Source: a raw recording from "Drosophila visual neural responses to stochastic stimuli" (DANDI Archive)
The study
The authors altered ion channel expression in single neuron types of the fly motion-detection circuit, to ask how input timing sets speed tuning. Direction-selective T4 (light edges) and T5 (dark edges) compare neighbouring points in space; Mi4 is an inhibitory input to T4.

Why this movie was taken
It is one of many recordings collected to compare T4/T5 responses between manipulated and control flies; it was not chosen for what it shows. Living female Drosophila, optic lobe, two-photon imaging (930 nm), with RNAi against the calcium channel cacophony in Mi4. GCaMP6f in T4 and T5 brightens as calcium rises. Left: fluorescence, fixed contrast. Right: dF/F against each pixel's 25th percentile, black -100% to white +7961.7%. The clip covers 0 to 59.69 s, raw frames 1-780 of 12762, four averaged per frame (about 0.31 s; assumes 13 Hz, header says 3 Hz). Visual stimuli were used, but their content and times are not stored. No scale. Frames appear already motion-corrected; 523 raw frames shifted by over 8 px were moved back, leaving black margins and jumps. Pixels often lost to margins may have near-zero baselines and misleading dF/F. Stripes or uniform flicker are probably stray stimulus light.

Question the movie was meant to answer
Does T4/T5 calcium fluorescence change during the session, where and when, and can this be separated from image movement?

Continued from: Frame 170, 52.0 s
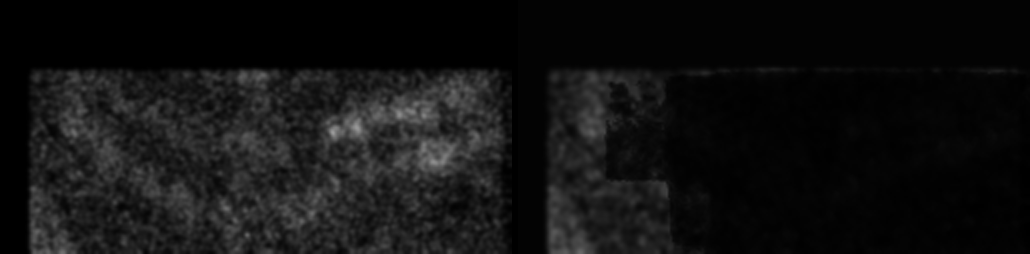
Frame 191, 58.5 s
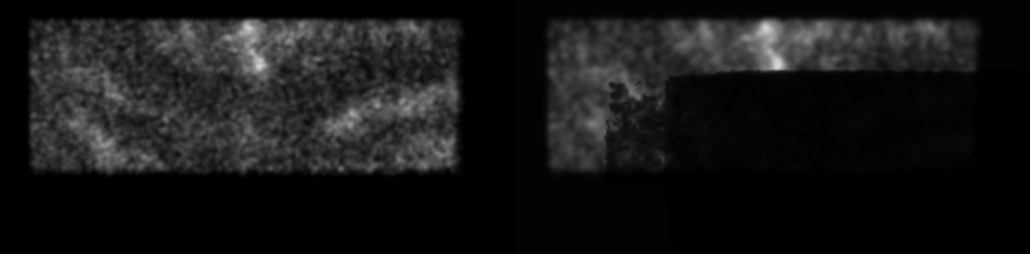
T4/T5 processes begin another response by 58.5 s, again as the background starts to lighten. The central upper cluster is already distinct at 57.8 s, when its neuropil is only partly averaged in, stronger at 58.2 s, and a compact core tapering downward by 58.5 s. It lies where the central cluster responded at 35 s, and dF/F follows its shape within the raised strip. The strip showed no such cluster at 55.4 s and was unsampled at 56.3 and 57.2 s, so the start may lie in that gap, but most of the rise is seen.

In the lower neuropil near the side margin, two slanting processes brighten between 58.2 and 58.5 s, much as one did at 10 s. The background has climbed by more than half since 56 s, as a brightening stimulus would cause, but the slanting band stays near its recent level, so light alone does not explain these focal rises. Near-zero baselines inflate the dF/F.

Before this, the main bands probably remain near rest. The slanting band, parallel band and side arc sharpen together at 52.9 s and soften by 54.2 s, as focus changes would produce. The side spot's focal dF/F at 52.9 s may be a brief rise, but focus explains it equally well.

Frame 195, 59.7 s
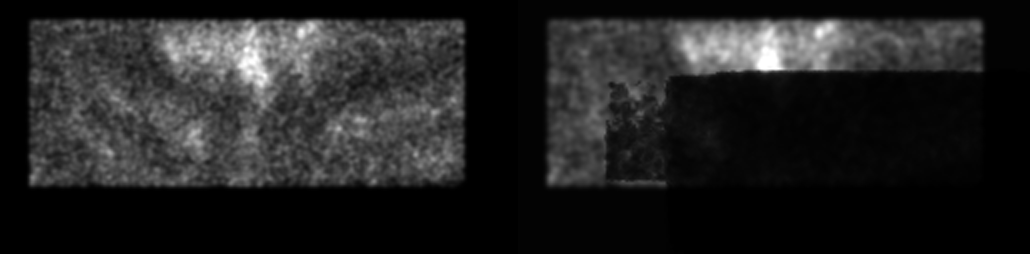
T4/T5 processes in the upper neuropil carry a strong calcium response as the clip ends, confirming the rise under way at 58.5 s. The central cluster changes little at 58.8 s, then brightens steeply to saturate the display at 59.1 s. A cluster nearer the side margin gains by 58.8 s and is bright at 59.1 s, and processes between them fill in by 59.4 s. At 59.7 s the central core softens while a smaller spot stands out on its other side, away from that margin. The centre leads, then the margin side, then the far side: the order seen near 11 s, but with the flanks reversed from 35 s. Different motion directions or differently tuned cells could recruit the same arbors in different orders.

In the lower neuropil the two slanting processes near the side margin peak at 58.8 to 59.1 s and fade by 59.7 s, while a patch nearer the centre grows from 59.1 to 59.7 s. The slanting band gains nothing beyond the background, which nearly doubles by the last frame. Tissue shifts blur single frames but cannot readily explain this selective order, and a brightening scene acting mainly on T4 is the likeliest drive. Near-zero baselines inflate the dF/F. The decay is not recorded, and none of this reveals Mi4's role.

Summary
T4 and T5 neurons compare differently timed inputs from neighbouring points, and their calcium rises when excitation outlasts inhibition. From other work, T4 prefers brightness increases and T5 decreases (PMC5582866). Mi4 supplies slow inhibition to T4; losing cacophony should weaken or retime it.

Here, dense T4/T5 arbors rested between six brief, focal responses, each near a change in diffuse background that is probably stray stimulus light. As the background lightened, upper clusters responded strongly at about 9.2–13.5, 34.5–37.5 and 58–59.7 s, with processes near the side margin joining. As it darkened, other mixtures responded: at 0.3 s the upper clusters, an uppermost strand and the patch below the slanting band; at 22.8–26.5 s the upper clusters and slanting band; at 46.5–49.8 s the slanting band, overlapped by weaker upper responses near 48–49 s.

Brief brightenings at 39.7 and 45.5 s stay near resting level. Dark or straight-edged regions reflected sampling, not inhibition or activation.

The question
Yes, for the main events. After aligning the tissue and subtracting a neighbouring gap, upper clusters rise two- to sevenfold over rest near 11 and 35 s and nearly as much at 59 s, in sequence, while the slanting band does not. The slanting band roughly doubles or more at 25 and 47–48 s. Aligned movement is at most about 4 pixels from 11.4 to 12.9 s; at 34.5–35.1 s the tissue drifts by about 6, yet the rise survives alignment, so movement alone does not explain these. Refocusing may contribute to band sharpness, to the 25 s event and to the slow fade of the patch after 0.3 s. Near-zero baselines make upper and side dF/F unreliable. One control of this genotype and four other flies show the same background cycle, and most, including that control, clearly respond at the same changes, so the timing is stimulus-driven. Amplitudes were not compared, so the movie says nothing about Mi4's effect.

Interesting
1. Responses alternate with the background: brightening near 10, 35 and 59 s, dimming at the start, near 23–25 and 47–49 s, a cycle of about 24 s. T4/T5 probably follow a repeated stimulus of light, then dark, edges. Confidence is high for shared timing, because other flies match it, and moderate for the stimulus reading, since its content is not stored. The stimulus log would test this; the interval assumes 13 Hz.

2. The same upper arbors are recruited in different orders: the centre leads each brightening, followed by the side-margin flank near 11 and 59 s but the far flank at 35 s. Different motion directions, or intermingled cells with different tuning, could do this. Confidence is moderate for the order, low for the cause. Edges moving in known directions, with layer-resolved, faster imaging, would test it.

3. Upper clusters respond to brightening and dimming alike, as expected where T4 and T5 terminals share a layer, whereas the slanting band clearly responds only at 25 and 47–48 s, while the scene probably dims. The band may hold T5 arbors, or another direction layer or set of columns. Confidence is low to moderate, given two band events and focus shifts. Light and dark edges in four directions, with a calcium-insensitive red marker to track focus, would distinguish these.

